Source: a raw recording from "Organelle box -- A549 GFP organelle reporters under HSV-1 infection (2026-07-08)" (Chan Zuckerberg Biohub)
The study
Live A549 human lung adenocarcinoma cells, each well carrying one GFP-tagged organelle marker, are left uninfected or infected with mCherry-tagged herpes simplex virus 1 (HSV-1) at MOI 3 and imaged on a spinning-disk confocal. For this marker there are 32 infected fields (wells B2, C2) and 18 uninfected fields (wells A2, D2).

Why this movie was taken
It is one field of an infected well (C2) in a collection made to follow organelles with and without infection; it was not chosen for what it shows. Top left: GFP-TOMM20, mitochondrial outer membrane, maximum projection that may not span the whole cell depth. Top right: label-free phase, one plane. Bottom left: viral mCherry, which fills infected cells, one plane. Bottom right: Hoechst (DNA), one plane. Seven frames, at 0, 3, 6, 9, 12, 15 and 18 h after virus was added; 0.351 µm per pixel. Cells can move, divide or detach unseen between frames. Fluorescence is reduced in size and shown at gamma 0.7 with fixed contrast; the brightest parts can saturate. Bleaching, drift and focus are not corrected. Fields of one well may overlap and are not independent replicates.

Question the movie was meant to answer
Do mitochondria, nuclei, cell shape and viral mCherry signal change over 18 h after virus is added, and if so when and in which cells?

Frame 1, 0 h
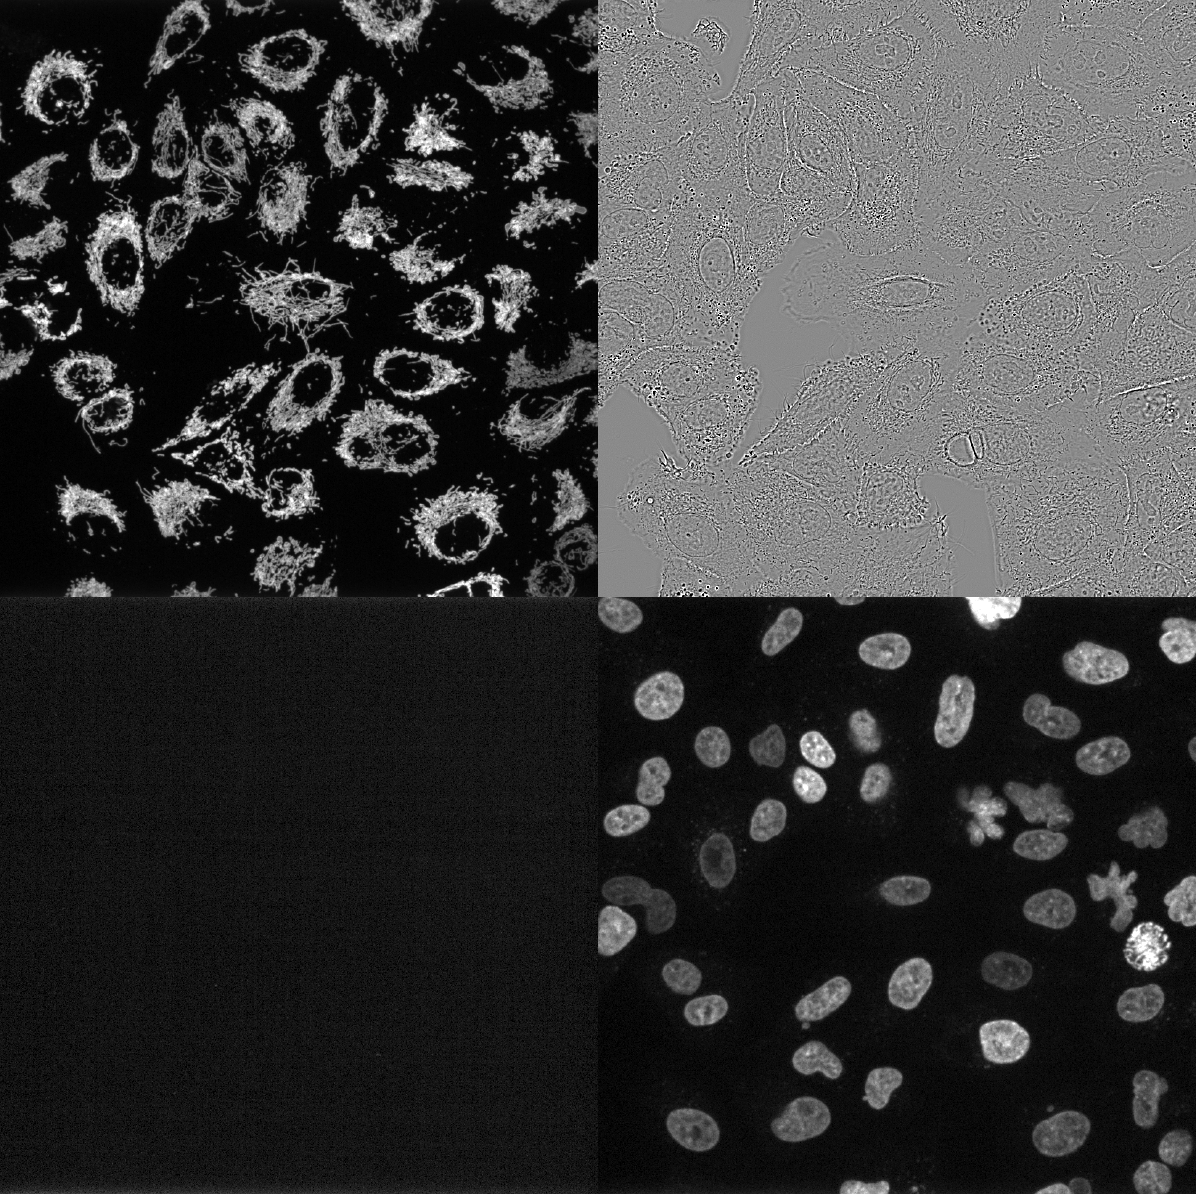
These A549 lung epithelial cells are at their pre-expression baseline: no cell shows mCherry above background, as expected if incoming genomes have not yet made detectable reporter. Virus has only just been added, so dark cells cannot be called uninfected.

GFP-TOMM20, part of the import machinery on the mitochondrial outer membrane, outlines filaments and short rods packed around most nuclei. Mitochondria normally fuse, divide and travel along microtubules, and one spread cell bordering a gap extends long, separate tubules outward. The cells form a flat, nearly continuous sheet with a few open gaps.

Most nuclei are smooth ovals with textured chromatin, but several are deeply lobed. That irregularity predates any viral effect and probably reflects the aneuploid tumour line. One nucleus has bright, clumped chromatin, probably early mitosis, so at least some cells may still be cycling.

From other work, HSV-1 capsids ride microtubules to nuclear pores and release DNA, which is transcribed in waves and replicated in compartments that push host chromatin aside. At MOI 3, about 95% of cells should receive an infectious dose if the titre holds for these cells. The experiment asks when each cell turns on mCherry, and whether its mitochondria, nucleus and shape change with it.

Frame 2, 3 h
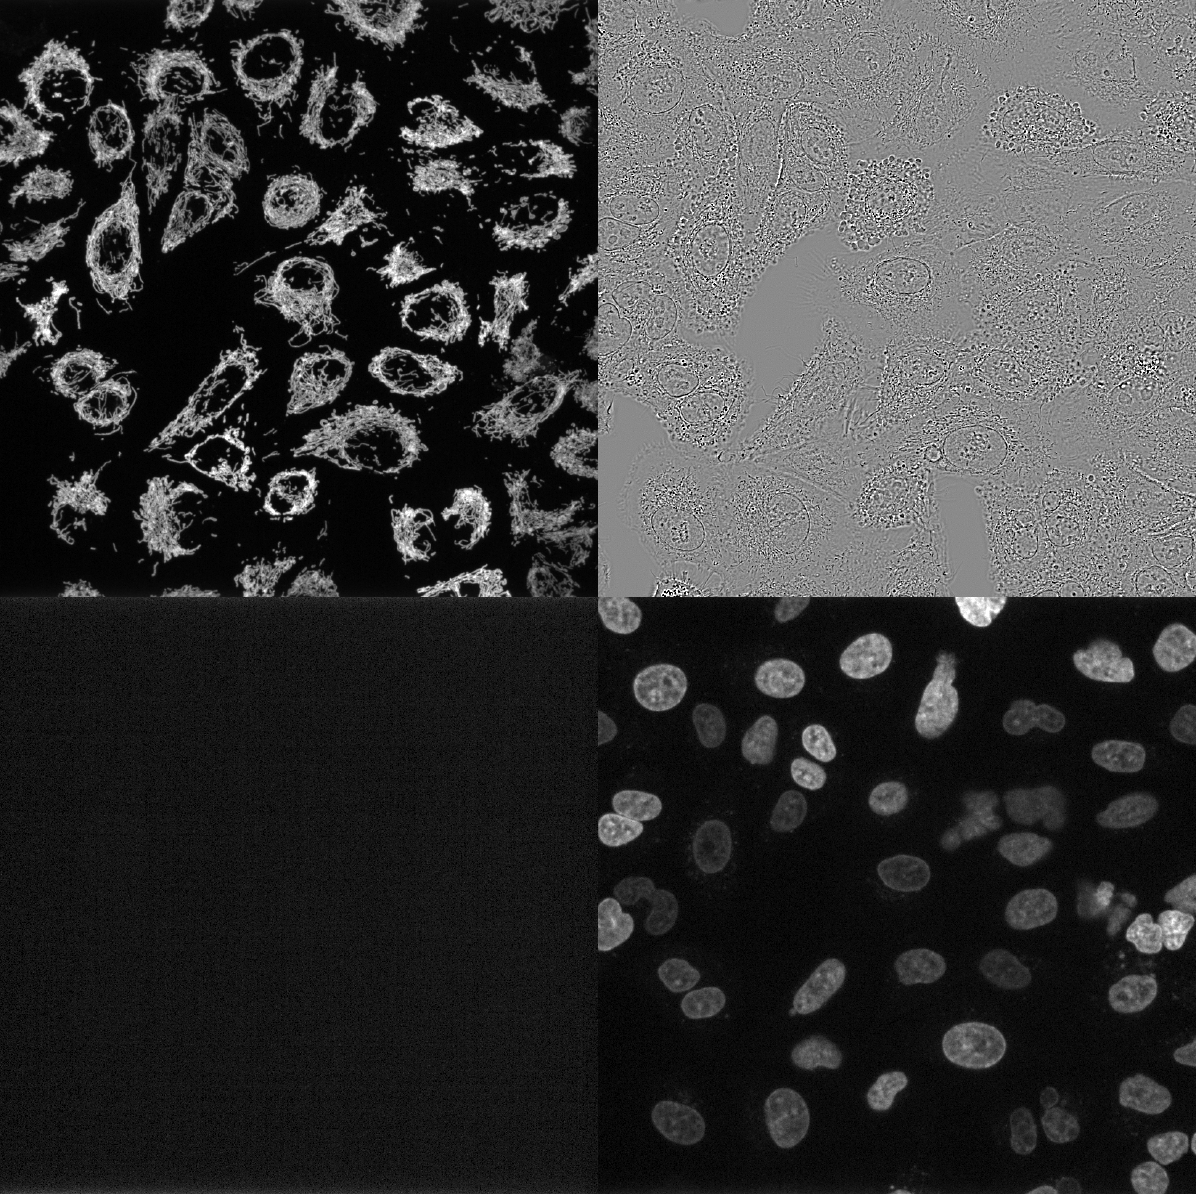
Infection is still silent by the reporter at 3 h: no cell shows mCherry above background. Entry and the first viral transcription could already be underway, because fluorescent protein must accumulate and mature before it is detectable.

The cells are still dividing. Two compact nuclei now lie side by side where the clumped chromatin was, supporting the earlier reading of mitosis. Near the lower gap, one large nucleus has been replaced by two smaller ones, each with its own mitochondrial cluster, so that cell very probably divided and shared out its network.

Mitochondria remain tubular, and in several cells the filaments look longer and easier to separate, so there is no sign of widespread fragmentation. The spread cell beside the gap has drawn its long tubules back around its nucleus. Two cells have contracted and become densely granular. The mitochondria of one have gathered into a compact ring, yet its nucleus stays intact and uncondensed, which argues against mitosis. Stress, changing adhesion or an early viral effect could explain this.

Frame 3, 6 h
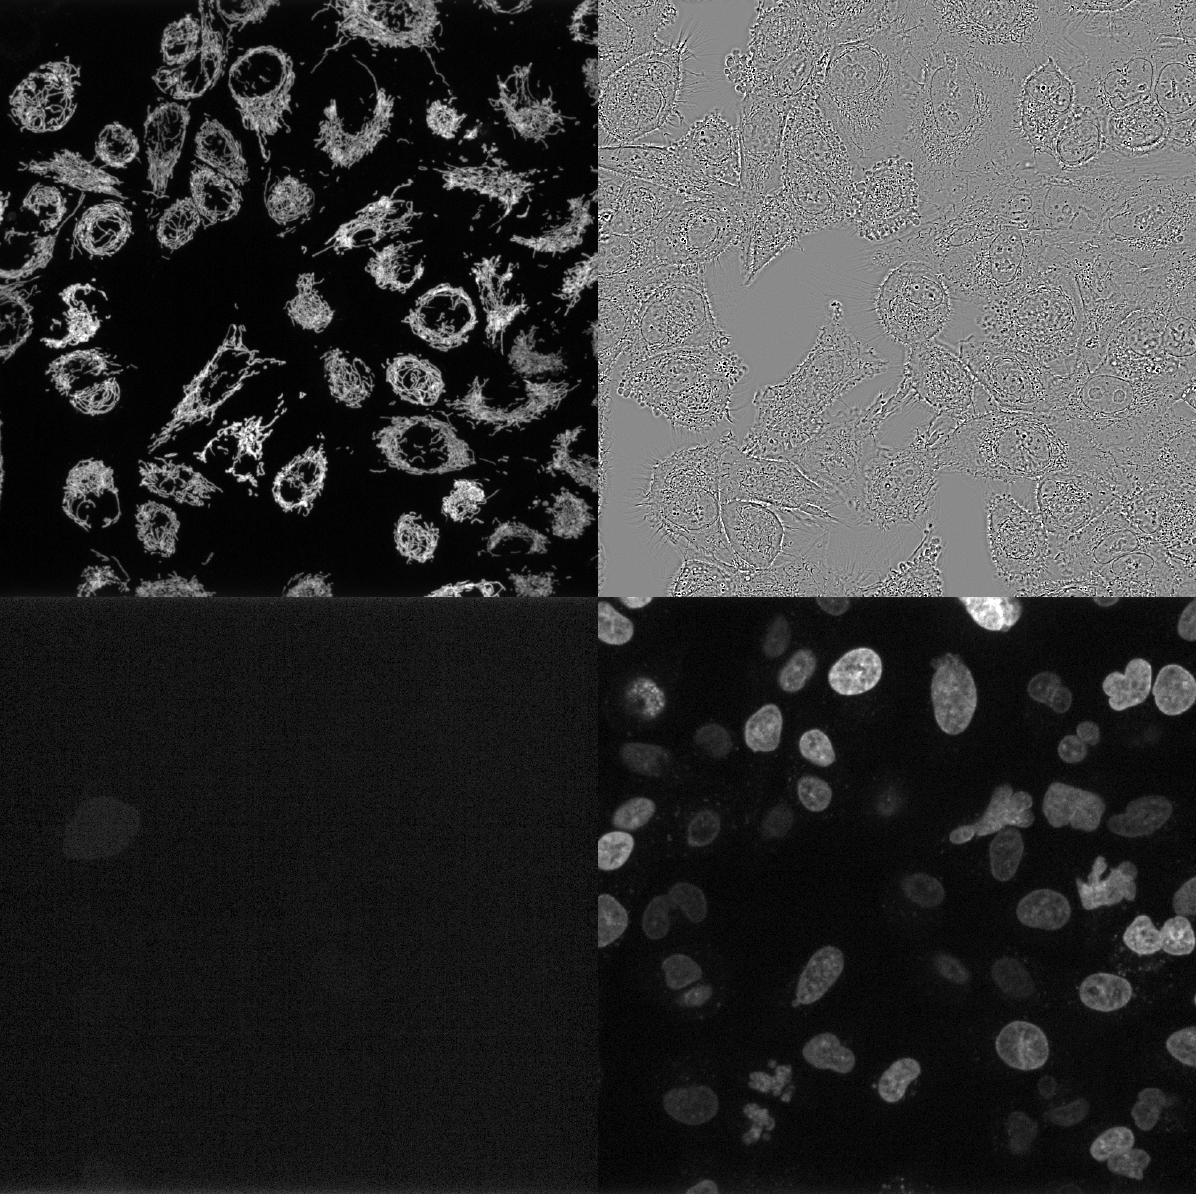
Viral mCherry has now become detectable, so expression of the reporter reached visibility between 3 and 6 h. The clearest expresser, left of the central gap, was elongated and has rounded; its still tubular mitochondria wind tightly around a smaller, dim nucleus with a brighter rim. A second, dimmer expresser lies at the lower edge, and a cell on the far side of the gap is probably just rising above background. HSV-1 replication compartments are known to push chromatin outward (PMC6832731), but one Hoechst plane cannot establish that here.

Other cells have also retracted without detectable mCherry. The central gap has widened, some margins bear thin retraction fibres, and a spread cell beside the gap has rounded and gathered its mitochondria. Gaps in two uninfected fields close over the same hours, so infection below reporter detection is the likelier cause, although stress is not excluded. The contracted cell with the mitochondrial ring stays compact, its nucleus now barely visible, perhaps out of plane.

Division probably continues: one lower-left nucleus has given way to two fragmented, multilobed nuclei, each with its own mitochondria, suggesting nuclei still reforming or faulty segregation. Mitochondria have gathered inward in many cells, and fewer short pieces lie free of the networks, so the shift so far is toward longer, gathered tubules.

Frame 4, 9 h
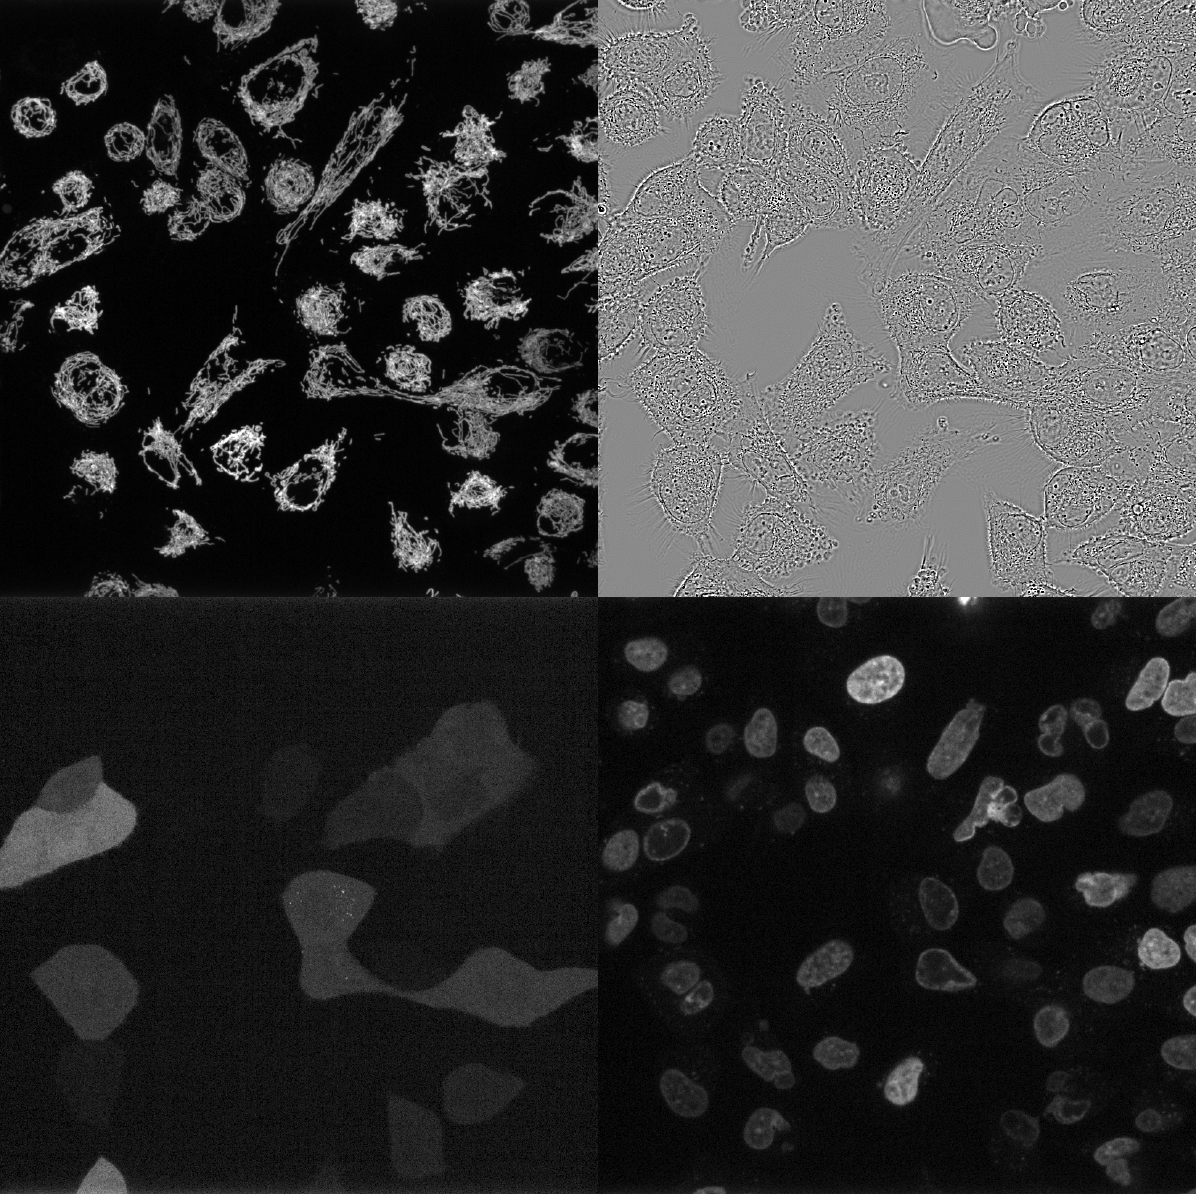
Viral gene expression has spread from two or three detectable cells to about a dozen, at very different levels. Staggered entry or genome activation probably explains the spread, though input dose could also contribute. The contracted, granular cell with the mitochondrial ring now shows faint mCherry, so its collapse at 3 h came well before its reporter and may have been an early effect of infection.

The first expresser has probably re-spread at the left margin. One even mCherry outline there now holds two nuclei, one rimmed and one textured; the textured one probably lay in a dark neighbour at 6 h, so the cells may have fused, or they overlap.

Several expressing cells, including two stacked beside the central gap, have nuclei with dim interiors and bright Hoechst rims. This strengthens the case for replication compartments pushing chromatin outward, but other expressing nuclei still look ordinary. The upper stacked cell already has fine mCherry puncta, most inside its nuclear outline.

Mitochondria are at their most continuous: long tubules run in expressing and dark cells alike, with fewer free short pieces than at 0 h. Long filaments run through a thin process joining two expressing cell bodies; fusion or simple overlap cannot be told apart. A reporter-dark cell above the gap has also elongated, so shape can change before mCherry is visible.

The fragmented lower-left nuclei are smoother, with small blebs, so they were probably reforming after division.

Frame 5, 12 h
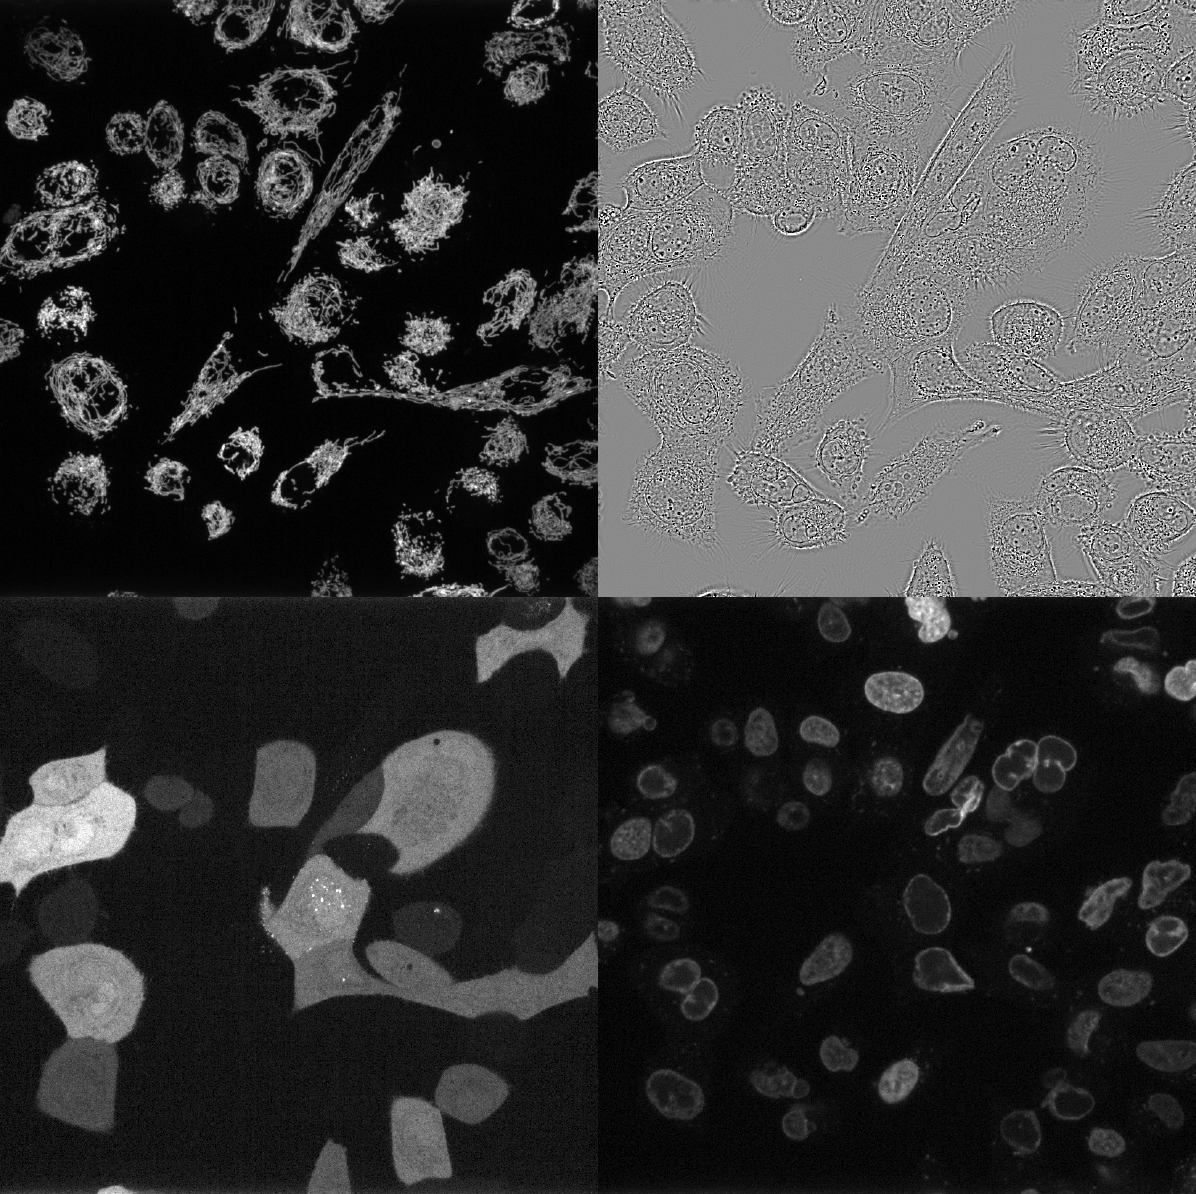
Viral gene expression is now both intensifying and spreading: the cells already expressing are much brighter, and roughly two dozen now show mCherry, many newly and faintly. Late activation of first-round genomes could explain the newcomers; so could spread from early-infected neighbours. The elongated cell above the gap is among the faintest newcomers, so it was probably infected when it elongated.

Nuclear remodelling now follows expression more closely. The lower-left expressers have dim-centred nuclei with Hoechst rims, and the elongated cell's nucleus is beginning to hollow, while dark cells beside the gap keep textured chromatin. In the brightest left cell only one of two nuclei is rimmed, and that one holds extra mCherry; the other stays textured. The upper cell of the stacked pair has enlarged its rimmed nucleus by roughly 40% in cross-section since 9 h. This fits expanding replication compartments pressing chromatin outward, which in other work is followed by nuclear swelling (PMC6832731).

Mitochondria begin to break up: several expressing cells, including two at the lower margin, now contain scattered short rods, one having been tubular at 9 h. Increased fission or reduced fusion is likely, but the brightest left cell still has many longer filaments, so mCherry level alone does not predict it.

In the upper stacked cell the mCherry puncta have multiplied and brightened, mostly inside its nuclear outline. That favours nuclear assemblies of reporter or a viral product over lysosomes, though one plane cannot identify them.

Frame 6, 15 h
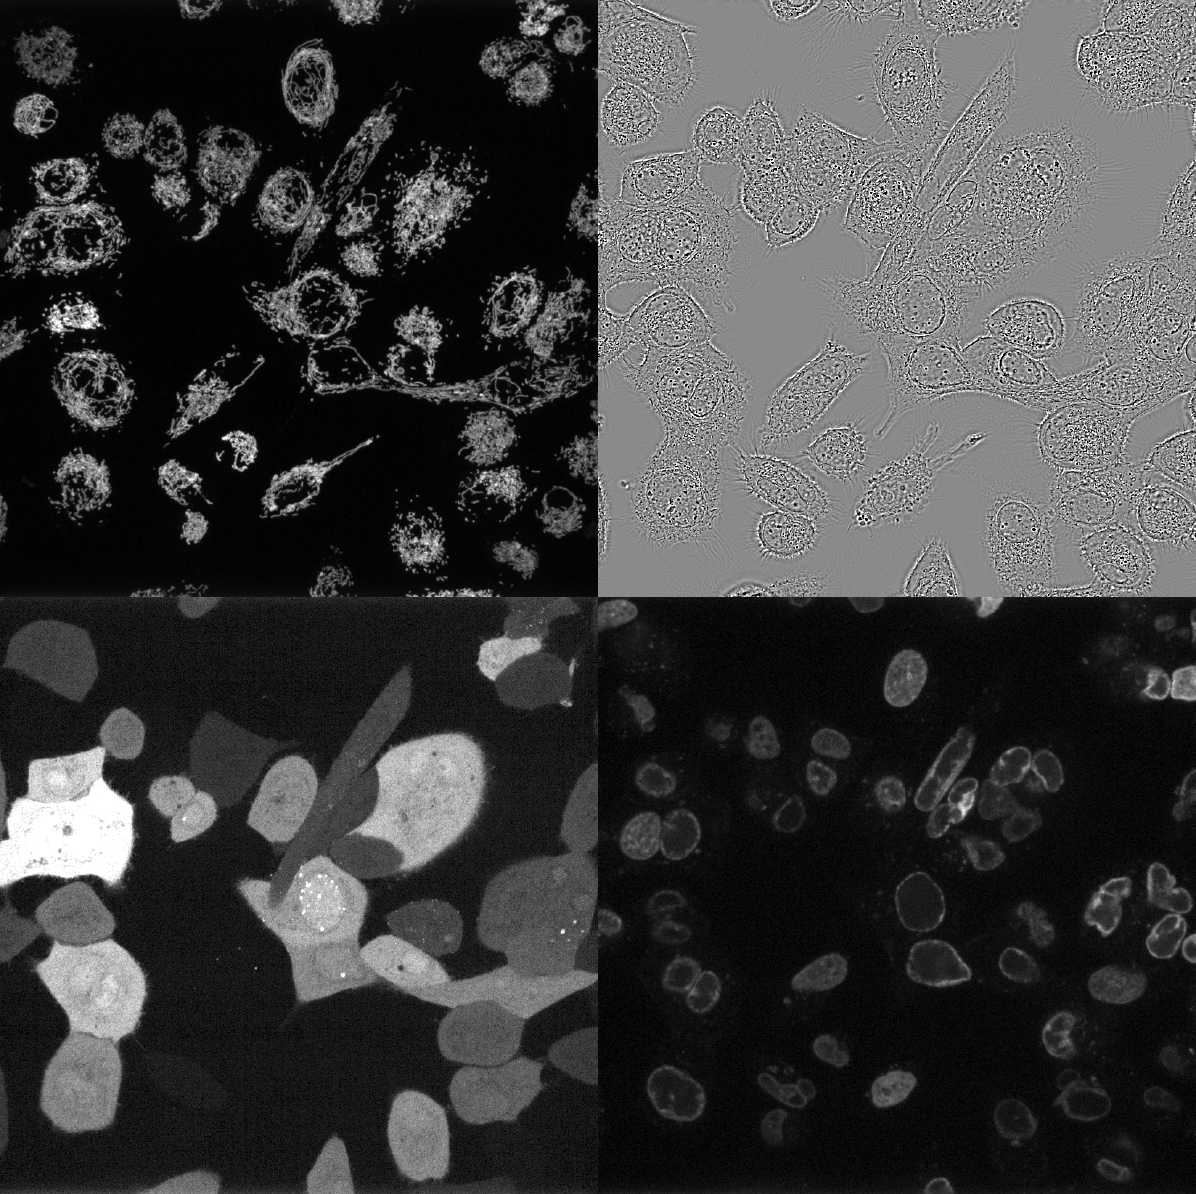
Viral gene expression has now reached most cells, and early expressers have brightened further, the brightest already saturating. The elongated cell above the gap, barely detectable at 12 h, is now clearly expressing. Newcomers could be late first-round activations or spread.

Mitochondria are breaking up more widely. Across the field, free short pieces make up about twice the share of mitochondrial area they did at 9 h, a rise absent from two uninfected fields. The large expresser right of the elongated cell has exchanged a dense network for scattered short rods, and the bright left cells have also lost long filaments. By contrast, a dark cell near the top keeps long, wrapped tubules and textured chromatin. Infection probably tips the balance toward fission, or blocks fusion as reported in other HSV-1-infected cells (PMC13585023, a preprint), but the process between two expressers remains filamentous, so timing varies.

The punctate cell's nucleus is enriched in mCherry, with many puncta still inside its outline. Its Hoechst stays rimmed, and the elongated cell's nucleus, starting to hollow at 12 h, now has a strong rim. The sheet has opened until bare gaps fill about a fifth of the field.

